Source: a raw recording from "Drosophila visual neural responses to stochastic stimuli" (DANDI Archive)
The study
The authors image neurons of the motion-detection circuit in the optic lobe of living Drosophila during visual stimulation. They alter ion channel expression in single cell types to ask how the timing of excitatory and inhibitory inputs relates to the speed tuning of motion detection. T4 cells, selective for the direction of moving light edges, receive excitation from Mi1 and Tm3 and inhibition from Mi4 and CT1.

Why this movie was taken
It is one of many recordings, here from a female control fly with no manipulation listed (Mi4_GC6f); the set also includes flies with RNAi against the calcium channel cacophony in Mi4. Mi4 neurons express GCaMP6f, which brightens as calcium rises. Two-photon imaging, 930 nm excitation, one grayscale fluorescence panel. The clip is a 59.69 s excerpt (195 frames) from raw frames 2897-3676 of 11577, with 4 raw frames averaged per movie frame (about 0.31 s each, assuming the stated 13 Hz; the series header says 3 Hz, taken to be an error). Lightly smoothed, fixed contrast, enlarged 2x. Frames appear already motion-corrected, so black margins and jumps may occur; bleaching is uncorrected. Stripes or uniform flicker are probably stray stimulus light. Scale, orientation and the stimulus during this clip are not recorded. The clip was not chosen for its content and may be uneventful.

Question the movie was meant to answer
How does calcium in control Mi4 neurons vary over time during a visual-stimulus session, and where in the field?

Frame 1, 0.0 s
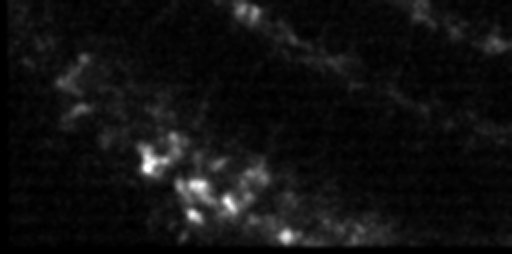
Mi4 neurons are columnar cells of the medulla, repeated roughly once per visual column. Each spans the layers with arbors in the outer medulla and in the inner layers down to M10, where T4 dendrites lie. Other work shows that they are GABAergic, respond to brightening with fairly slow, sustained depolarization, and receive strong input from L5. Voltage-gated calcium channels such as cacophony couple that depolarization to calcium entry and GABA release. Mi4 input is offset from the Mi1 and Tm3 excitation on the T4 dendrite, so its timing helps determine which direction and speed T4 passes. This control fly has cacophony intact, and GCaMP6f reports how calcium in these arbors varies during the visual session.

At the start, calcium-reporter signal is concentrated in a broken row of compact, branched clumps, probably varicose Mi4 arbors of neighbouring columns within one medulla layer. A second, fainter strand runs roughly parallel and may be another arbor layer or passing neurites; no cell bodies are obvious. Clumps differ strongly in brightness, but one frame cannot separate higher calcium from more indicator, denser neurite or better focus. This frame is therefore only a reference: whether any column is active must come from changes over time.

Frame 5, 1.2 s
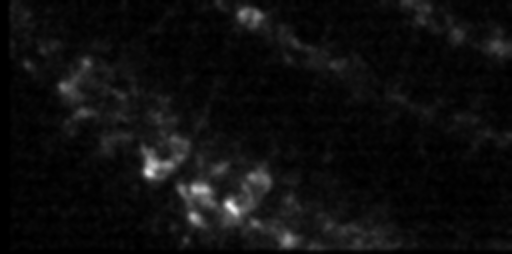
The Mi4 arbors show no clear calcium transient over this first second. The same clumps stay lit in the same order along the row, and no column switches on. The brightest branched clump and several varicosities beside it are modestly dimmer by 1.2 s, while the elongated varicosity next to them holds its signal. Some of the dimming is uneven, with partial rebounds between frames, so it is not a clean shared decay.

A fall in calcium as Mi4 depolarization relaxes could look like this, since GCaMP6f can report declines within a second. However, the whole tissue also shifts slightly, and some arbors change outline, becoming more ring-like. A small focus change is therefore at least as likely. The persistent signal probably reflects resting calcium combined with dense neurite and indicator. A response would be more convincing if arbors brightened and recovered without changing shape.

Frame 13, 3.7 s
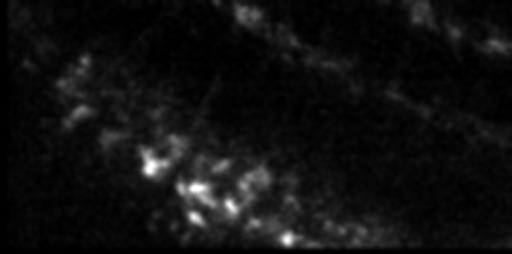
Mi4 calcium still shows no clear, field-wide response, but several neighbouring arbors end brighter just after the display seems to change. Near 2.8 s the stray stimulus light in dark tissue switches from regular stripes to irregular frame-to-frame brightness, which probably marks the start of a flickering stimulus. In the middle of the row, the horizontal varicosity brightens by about a quarter from 2.2 to 3.7 s, and the small oblique varicosity between it and the looped arbor by about half from 2.5 s. The elongated varicosity dims after 1.5 s but is back by 3.7 s, and the looped arbor recovers with it. The branched clump changes little.

Repeated brightening within the flicker could depolarize several Mi4 cells and raise their calcium together, although the horizontal varicosity begins to climb slightly before the switch. Focus remains a strong rival: at the end of the row one branch fades as its neighbour brightens, the looped arbor becomes more granular, and the paired varicosity on the separate strand loses its sharp outline and about a third of its signal by 3.4-3.7 s. The horizontal varicosity, which largely keeps its shape, is the best candidate for a modest calcium rise, though not a convincing one.

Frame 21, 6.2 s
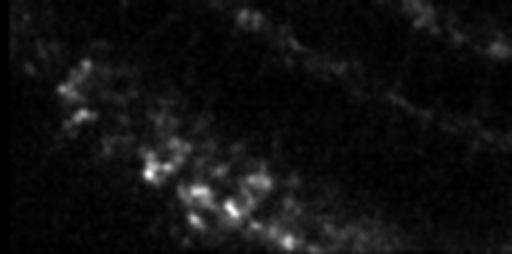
Mi4 calcium probably stays modestly raised in the middle of the row until about 4.6 s, then dips across several columns. After a brief sag at 4.3 s, the horizontal varicosity, the elongated varicosity and the looped arbor are bright at 4.6 s and lose roughly a fifth to a third of their signal by 4.9-5.2 s. The horizontal varicosity recovers only partly. The irregular stray light continues and is itself dimmest at 4.9-5.2 s, far too weak to account for the change in the arbors. A darker moment in the flicker, relaxing Mi4 depolarization over several columns, could lower calcium this way, but what those columns saw is unknown.

Tissue movement probably explains part of it. The elongated varicosity and looped arbor brighten and dim together while the looped arbor changes outline. The paired varicosity on the separate strand drops by more than a third between 4.0 and 4.9 s and stays dim, while the arbors at the far end of the row become sharper and brighter by 6.2 s. Opposite changes at the two edges of the field are what a tilt through the focal plane would give.

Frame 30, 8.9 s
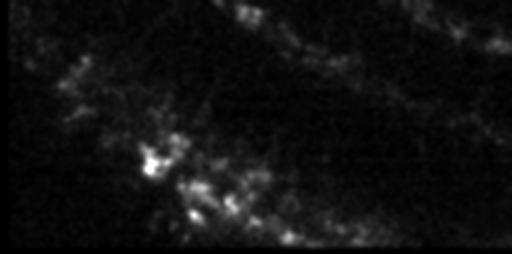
The Mi4 arbor forming the branched clump brightens sharply, about a second after the display seems to change. After a shared dip near 7.1 s, it recovers by 7.4-8.0 s. At about 7.7 s the stray light returns from irregular flicker to regular stripes, probably a steady display. Between 8.6 and 8.9 s the clump's dense base gains about a quarter and its side branch about a third, while largely keeping their outline. Depolarization opening voltage-gated calcium channels throughout the arbor could do this. The horizontal varicosity next to it barely changes, but the rise is not confined to one column: the paired varicosity on the separate strand gains more than a third in the same step, and its beaded strand brightens too.

Movement still competes as an explanation. In the last step the elongated varicosity turns two-lobed with little change in its total signal, the looped arbor fades, and the paired varicosity becomes crisper, as expected if the tissue tilted or moved through focus. The end-of-row arbors fade in sequence, the upper by about 7 s and the lower by about half between 7.7 and 8.9 s, so their earlier brightening did not last.

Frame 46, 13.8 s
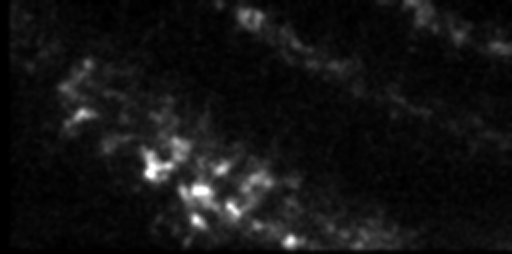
The Mi4 arbors now give the best evidence so far for a calcium rise shared across neighbouring columns, and it starts as the display seems to begin flickering. The middle arbors first dim by 9.8 s, while the branched clump stays partly raised until about 11 s and the paired varicosity on the separate strand stays bright. The horizontal varicosity recovers by 11.7 s. At about 12.7 s the stray light in dark tissue changes from regular stripes to irregular flicker. By 13.5 s the clump's side branch and the small oblique varicosity have brightened by half or more, and the looped arbor and lower end-of-row arbor gain as well. The paired varicosity gains about a quarter from 12.3 to 12.9 s, then slips back.

Brightening within the flicker could depolarize many Mi4 cells and open their voltage-gated calcium channels, so this is a plausible visual response. Stray light itself is too weak to explain it, and it is darkest at 13.2 s while the arbors are bright. Focus still contributes: arbors blur at 12.3 s and sharpen afterward. However, several have similar outlines at 11.4 and 13.8 s yet are brighter at the later time, which favours added calcium.

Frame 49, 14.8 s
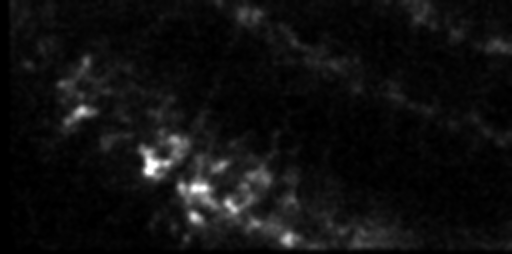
Calcium in the Mi4 arbors probably starts to fall from the shared high of 13.5-13.8 s, although the irregular flicker of the stray light continues. The small oblique varicosity loses about a third of its signal and the looped arbor about a quarter by 14.8 s, and the horizontal varicosity and the clump's side branch dim too. The dense base of the branched clump stays bright, as does the lower end-of-row arbor. If Mi4 depolarization is relaxing after its first response to the flicker, fewer calcium channels stay open and clearance dims GCaMP6f over about this time. Mi4 in other work holds its response to lasting brightening, but rapid flicker need not provide a lasting bright input.

The paired varicosity on the separate strand dims most, by about two fifths, after its smaller gain. At the same time the horizontal varicosity looks two-lobed and the looped arbor more broken up, so a focus shift probably contributes. The fall is partial and uneven, and the columns may differ in their local input.

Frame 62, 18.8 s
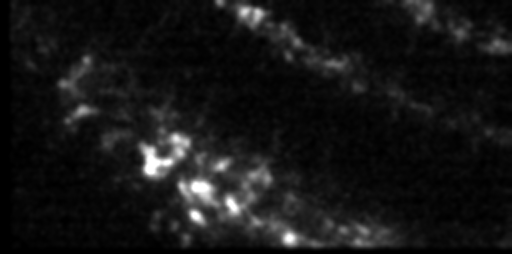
Mi4 calcium probably rises abruptly across many columns and in more than one arbor layer, giving the strongest response candidate so far. Until 18.2 s the row mostly fluctuates: the branched clump falls from 15.4 to 17.5 s and recovers, and the lower end-of-row arbor loses nearly half its signal after 17.2 s. The stray light returns to regular stripes near 17.7 s, probably a steady display. About a second later, at 18.8 s, the branched clump, horizontal varicosity and elongated varicosity brighten together. The paired varicosity and its beaded strand gain about three quarters or more in one step, and the more distant strand nearly doubles.

Dark tissue between the strands stays dark, which argues against stray light. The arbors keep their outlines while gaining far more than in earlier fluctuations, so focus is a poor explanation. A widespread input could depolarize many Mi4 cells and open calcium channels throughout their arbors, but the delay of about a second after the display change fits loosely, so a change in the fly's state is also possible. The rise is uneven at the end of the row: the upper arbor gains moderately, while the lower one stays below its 14.8 s level. The strand's joint brightening suggests that it contains active Mi4 varicosities, not just passing neurites.

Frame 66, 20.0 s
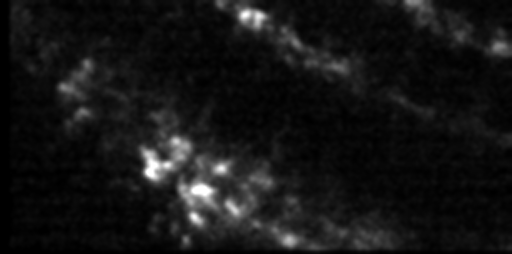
Mi4 calcium probably keeps rising for another 0.3-0.9 s after the jump at 18.8 s, then begins an uneven decline. The paired varicosity and its beaded strand climb until 19.4-19.7 s, to more than twice their level just before the jump, while the distant strand peaks near 19.1 s. The branched clump and horizontal varicosity hold, and the upper end-of-row arbor joins by 19.4 s. The rise was therefore not a one-frame flash, and calcium entry through open channels probably outpaced clearance throughout the strands, as Mi4's fairly sustained depolarization would allow.

From 19.7 s, the looped arbor and the elongated varicosity beside it dim sharply. By 20.0 s, the side branch of the clump and the distant strand are weaker too, while the horizontal and paired varicosities hold up best. The lower end-of-row arbor goes the other way from the rest, falling throughout. Columns could differ because local input, and therefore calcium-channel opening, ends at different times. However, the arbors blur at 19.7 s, so a focus shift probably exaggerates the difference. The widespread rise is well supported, but its recovery is incomplete.

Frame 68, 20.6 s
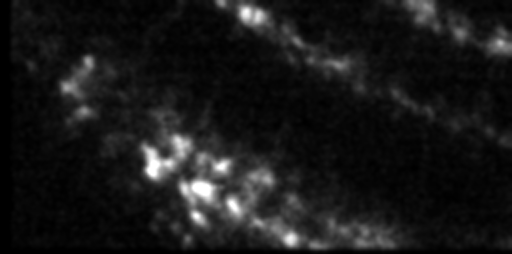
Mi4 calcium probably rises again across several columns, interrupting the decline I described at 20.0 s. At 20.3 s the row and both strands dim. By 20.6 s the horizontal varicosity, the elongated varicosity and the dense base of the branched clump brighten together, with the clump's side branch and the small oblique varicosity. The paired varicosity gains about a quarter over 20.3 s, and the distant strand brightens by about four fifths. The upper end-of-row arbor brightens for a second frame running, so at least one column there takes part, while its lower neighbour stays weak. Renewed depolarization would reopen calcium channels and could raise GCaMP6f signal this quickly, so Mi4 input may be fluctuating rather than simply ending.

The stray light stays in its regular striped state, so no change of display accounts for this second rise. Tissue between the strands stays dark, which again argues against stray light. The side branch becomes more compact and the horizontal varicosity broadens, so focus may contribute. A rise seen in only one frame needs to persist before it counts as a response.

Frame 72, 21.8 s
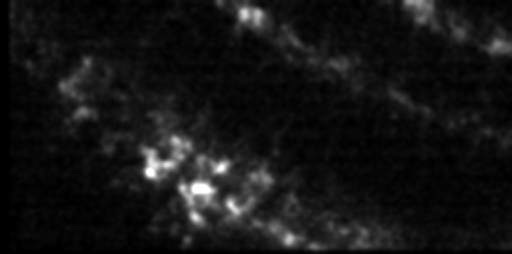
Mi4 calcium probably peaks at about 20.9 s, then falls across many columns over the next 0.9 s. This is the clearest shared decline since the jump at 18.8 s. At 20.9 s the side branch of the branched clump, the paired varicosity and the distant strand exceed their first peak, so the renewed rise I doubted at 20.6 s did outlast one frame. By 21.8 s the side branch and the paired varicosity with its beaded strand have lost a third or more of their signal, and the elongated varicosity, the distant strand and the upper end-of-row arbor have dimmed too. If Mi4 depolarization is relaxing, fewer calcium channels open and clearance wins, a fall GCaMP6f can follow at this speed.

Most arbors keep their outlines from 21.2 s on, which favours calcium over focus, although a thin link to the looped arbor sharpens, so focus is not excluded. The horizontal varicosity stays bright, perhaps because display saturation hides its decline, and the lower end-of-row arbor stays weak. The stray light keeps its regular stripes throughout, so the fall needs no change of display.

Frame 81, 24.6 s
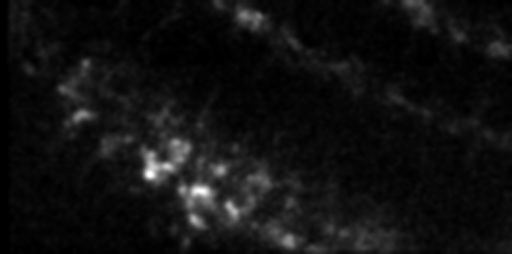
Calcium in the Mi4 arbors probably keeps falling, with a brief interruption when the display seems to start flickering again. The paired varicosity and the distant strand both lose nearly half their signal over the next 2.8 s. Near 22.7 s the stray light changes from stripes to irregular flicker. At 23.1 s the clump's side branch, the small oblique varicosity and the paired varicosity all rebound by about a sixth to a quarter, before the decline resumes. A short depolarization at flicker onset, reopening calcium channels in many Mi4 cells, could do this on top of the slower relaxation. The bright core of the horizontal varicosity holds until about 23.4 s, then contracts, consistent with my suspicion that saturation had hidden its decline.

The end-of-row arbors differ: the lower one brightens from 23.1 s and stays brighter than at 21.8 s, while a faint arbor between it and the branched clump emerges by 24.0 s and partly fades. These columns could be responding to the flicker, but neurites coming into view nearby make tissue tilt at least as likely. The dense base of the clump stays bright, but it sits near the display limit, so its changes are partly hidden.

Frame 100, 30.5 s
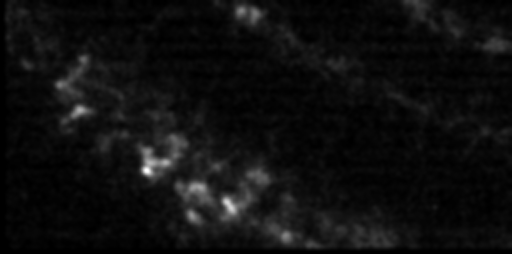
Mi4 calcium probably completes its relaxation at different times in different layers. The paired varicosity and the distant strand are back near their levels before the 18.8 s jump by about 25.5 s, so the large shared episode ends there, roughly 4-5 s after its peak. The row sinks further: the horizontal varicosity loses its bright core in steps until about 28.6 s, and the small varicosity between it and the looped arbor fades to a trace by 28.6 s. Waning depolarization could let calcium clearance outpace entry this way, though uncorrected bleaching may contribute.

The stray light returns to regular stripes near 27.7 s, probably a steady display. Over the next two seconds the paired varicosity regains about three quarters of its signal, while the elongated varicosity and looped arbor pass through a low near 28.3 s. At 29.5 s the horizontal varicosity and the branched clump, including its side branch, brighten together; by 30.5 s both fall back while the elongated varicosity brightens. Neighbouring columns might be receiving input at different times, but the paired varicosity separates into two lobes and the upper end-of-row arbor sharpens over the same second, so a focus shift is at least as likely.

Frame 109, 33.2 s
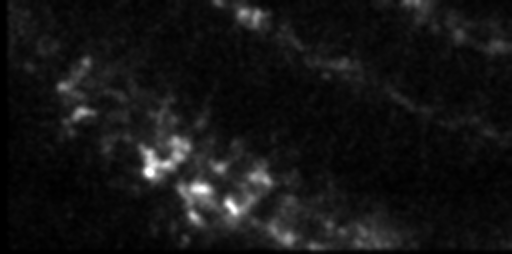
Mi4 calcium probably rises again across neighbouring columns between 32.9 and 33.2 s, as the display seems to begin flickering. After sagging to a shared low near 32.3 s, the row changes little until the stray light switches from stripes to irregular flicker at about 32.8 s. By 33.2 s the clump's side branch and the small varicosity between the horizontal one and the looped arbor brighten by three quarters or more, the horizontal varicosity by more than half, and the clump's base and looped arbor by about a third. The small varicosity's return means bleaching alone cannot explain its fade. The paired varicosity and its beaded strand also gain, while the end-of-row arbors only return to about their 30.5 s level.

The earlier shared rise at 13.5 s also followed a switch to flicker within a second, so a brief Mi4 response to flicker onset is now the simplest reading: brightening depolarizes many cells and opens their calcium channels. The rise is concentrated in the row and is much smaller in the strands than the 18.8 s jump. Dark tissue brightens slightly in this frame from stray light, too little to explain the row. Fine neurites beside the clump sharpen, so focus probably adds to it.

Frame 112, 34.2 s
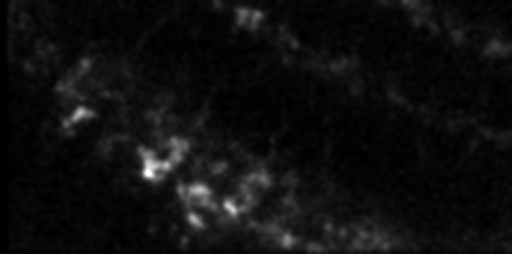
Mi4 calcium probably falls again almost at once, so the rise at 33.2 s was a brief transient. By 33.5 s the horizontal varicosity has already dimmed. By 33.8 s the small varicosity beyond it has faded again, and the elongated varicosity, the clump's side branch, the looped arbor and the beaded strand are weaker. Most stay low at 34.2 s, although the stray light shows that the irregular flicker goes on. A brief depolarization at flicker onset could do this: calcium channels close soon after opening, and clearance lowers GCaMP6f signal within a second. The arbors dim even at 33.8 s, when stray light is brightest, so their signal is not simply following light leaking into the detector.

The clump's dense base changes least. The lower end-of-row arbor broadens and stays bright while its upper neighbour fades, and the looped arbor becomes more ring-like, so tissue movement probably contributes. The horizontal and elongated varicosities largely keep their outlines as they dim, which favours a short, shared calcium transient.

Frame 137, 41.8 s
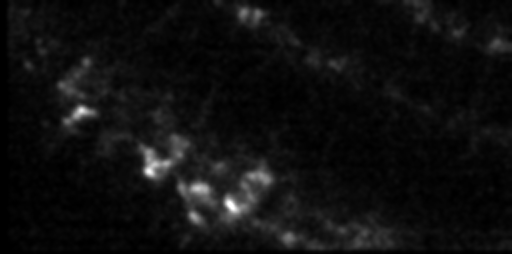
Mi4 calcium shows no widespread response like the jump at 18.8 s. Instead, neighbouring arbors fluctuate partly out of step around a shared low near 39.4 s. The elongated varicosity and looped arbor are brighter at 35.4-36.6 s, and the looped arbor fades by 38.2 s while the branched clump and horizontal varicosity hold. Most of the row then dims at 39.4 s. By 40.6 s the elongated varicosity and looped arbor rebound together, but the horizontal varicosity recovers only by 41.8 s and the clump's side branch stays weak. The paired rebound could be one Mi4 column depolarizing and admitting calcium before its neighbour, if those two arbors belong to the same cell, which is a guess.

The lower end-of-row arbor changes most. It climbs by about half while the stray light flickers, then loses nearly half its signal within a second after regular stripes return near 37.7 s, and partly recovers by 40.9 s. Its signal is therefore not steady baseline: its Mi4 calcium may follow the display, or the tissue may tilt when the display changes. A tilt fits the paired varicosity on the separate strand, which is dim during the flicker and brighter and sharper at 40.0-40.6 s.

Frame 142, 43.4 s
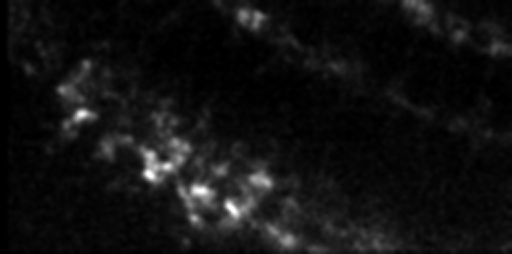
Mi4 calcium probably rises across several neighbouring columns at 43.1-43.4 s, shortly after the display seems to begin flickering. Following a slight shared dip at 42.8 s, when the stray light changes from stripes to irregular flicker, the branched clump brightens in both base and side branch. The horizontal varicosity regains its bright core, and the small varicosity beyond it gains nearly half. The distant strand brightens too, and so does the bead farther along the row. Brightening within the flicker could depolarize many Mi4 cells and open their calcium channels within a second. The rises at 13.5 and 33.2 s followed the same kind of change in the display, and the three are about ten or twenty seconds apart, which strengthens the case for a visual response.

The response is uneven: the elongated varicosity was already bright and stays so, and the lower end-of-row arbor does not rise. Focus probably contributes, because fine neurites around the clump and the faint arbor toward the row's end come into view, while the looped arbor has become more compact.

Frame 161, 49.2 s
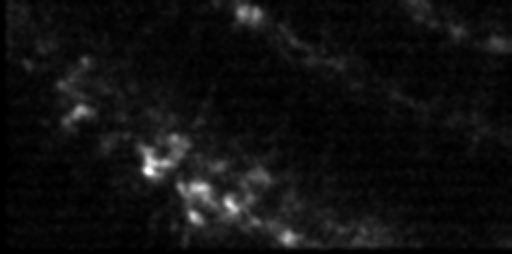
Mi4 calcium probably falls in several columns within a second of the 43.4 s rise, so that rise was short, like the one at 33.2 s, although the flicker continues. By 44.3 s the horizontal and elongated varicosities, the looped arbor, the paired varicosity and the distant strand have dimmed, as expected if depolarization ends, calcium channels close and clearance takes over. The clump's side branch and the lower end-of-row arbor hold up.

The arbors then separate into groups. The horizontal varicosity recovers by 45.2 s and mostly stays bright, whereas the elongated varicosity and looped arbor sink together to a low near 46.5-47.7 s and recover together by 48.6-49.2 s. That supports my guess that those two belong to one cell or column, which could be receiving different input from its neighbour.

The late recovery follows the return of regular stripes in the stray light near 47.8 s. The paired varicosity brightens by about three quarters over the same second and a half, while the lower end-of-row arbor loses about a third. Opposite changes at the two edges of the field suggest a tilt through focus when the display changes, although calcium that follows the display could also contribute.

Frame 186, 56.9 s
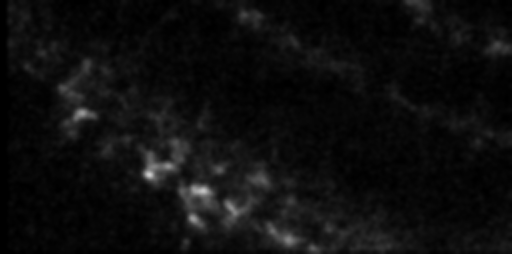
Calcium in one Mi4 arbor group probably rises for about two seconds, then gives way to a shared rise in its neighbours. The elongated varicosity and looped arbor brighten together from 51.4 s, peak at 52.6-52.9 s and dim by 53.8 s, with a curved neurite joining them most clearly at the peak. Few other row arbors change with them, which strengthens my guess that the two belong to one cell or column. The stray light still shows regular stripes as this rise begins.

Near 52.8 s the stray light turns to irregular flicker. By 53.5 s the horizontal varicosity, the branched clump, the small varicosity beyond it and the lower end-of-row arbor brighten by about a fifth to two thirds, just as the first group falls. Most drop back by 54.2 s, and the horizontal varicosity rises again near 55.1 s. This is a further short rise after flicker onset, as at 33.2 and 43.4 s, and a brief Mi4 depolarization opening calcium channels would fit. Tilt also contributes, because the paired varicosity brightens and sharpens by 52.9 s, then dims while the end-of-row arbor gains. By 56.9 s the branched clump, including its base, and most of its neighbours are dimmer, perhaps a shared fall in calcium.

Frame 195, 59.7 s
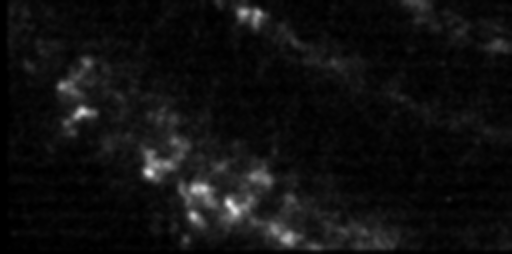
Mi4 calcium may be rising in several columns as the clip ends, after a low near 58-59 s that continues the shared fall I suggested at 56.9 s. The elongated varicosity brightens from 58.8 s and most strongly by 59.7 s, with the looped arbor gaining beside it. The end-of-row arbors and the bead farther along the row recover in the same last step, but the horizontal varicosity regains only part of its signal. Depolarization reopening calcium channels could act this fast, with its strength differing between columns.

The stray light returned to regular stripes near 57.8 s, so this is not a response to flicker onset. The paired varicosity more than doubles from 57.8 s and again sharpens into two lobes, as it has brightened after earlier returns to stripes, while the distant strand does not gain. Focus therefore probably contributes, and no recovery can be seen. Across this minute the 18.8 s jump and its decline remain the largest widespread Mi4 episode, but it followed only one of the switches to a steady display. The smaller rises that begin within about a second of flicker onset are the better candidates for a visual response.

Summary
Mi4 cells, GABAergic columnar neurons of the medulla, help set T4's direction and speed tuning. Depolarization opens calcium channels such as cacophony, and calcium entry drives GABA release; GCaMP6f reports that calcium. Here the arbors formed a broken row plus two fainter strands, probably other layers.

Stray light in dark tissue alternated every 5 s between regular stripes, probably a steady display, and irregular flicker, which began near 2.8, 12.7, 22.7, 32.8, 42.7 and 52.8 s. Middle-row arbors brightened briefly after most flicker onsets, clearest at 13.5, 33.2, 43.4 and 53.5 s, weaker at 3-4 s, and only a small rebound at 23.1 s. They faded over about one to two seconds. One much larger episode began at 18.8 s, about a second after a return to stripes. The strands rose to two to three times their earlier level, with peaks near 19.4 and 20.9 s, and were back near it by about 25.5 s; parts of the row sank until 28.6 s. Focus shifts contributed throughout, and bleaching may have lowered later signals.

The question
The movie answers in part. Mi4 calcium probably varied in three ways: short rises after flicker onset, mainly in the middle row; one multi-second episode in the row, both strands and the upper end-of-row arbor; and local fluctuations, such as the elongated varicosity and looped arbor at 52.6-52.9 s. The repeated timing makes the short rises likely visual responses, and one of three other control flies showed clear rises at three flicker onsets in the later part of its clip. The large episode kept the arbors' outlines, so it was probably calcium rather than focus, but it followed only one of the switches to stripes, so its cause is unknown. The images, and perhaps the tissue tilt, that each column received are not recorded, and stray light gives only the timing.

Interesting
1. The small rises followed the display, but the largest did not repeat with it. The 18.8 s episode might reflect a change in the fly's state: walking, flight and octopamine alter fly motion-sensitive neurons in some studies (PMC4443275). The stimulus content may also have differed. Low to moderate confidence; record behaviour and the stimulus file, repeat the sequence, and image in darkness.

2. Opposite edges of the field followed the 5 s cycle in opposite directions. The lower end-of-row arbor was about a third brighter during flicker and fell after each of five switches to stripes, while the paired varicosity was brighter during stripes. The tissue also shifted slightly with the cycle, so a tilt locked to the display may explain much of this. Low confidence in a calcium cause; add a calcium-insensitive red marker and image a volume.

3. The elongated varicosity and looped arbor rose and fell together through the whole minute. They even did so when the horizontal varicosity did not, as at 46.5-47.7 and 52.6 s. They probably belong to one cell or column, although shared movement through focus could mimic this. Moderate confidence; label single Mi4 cells sparsely and trace them.

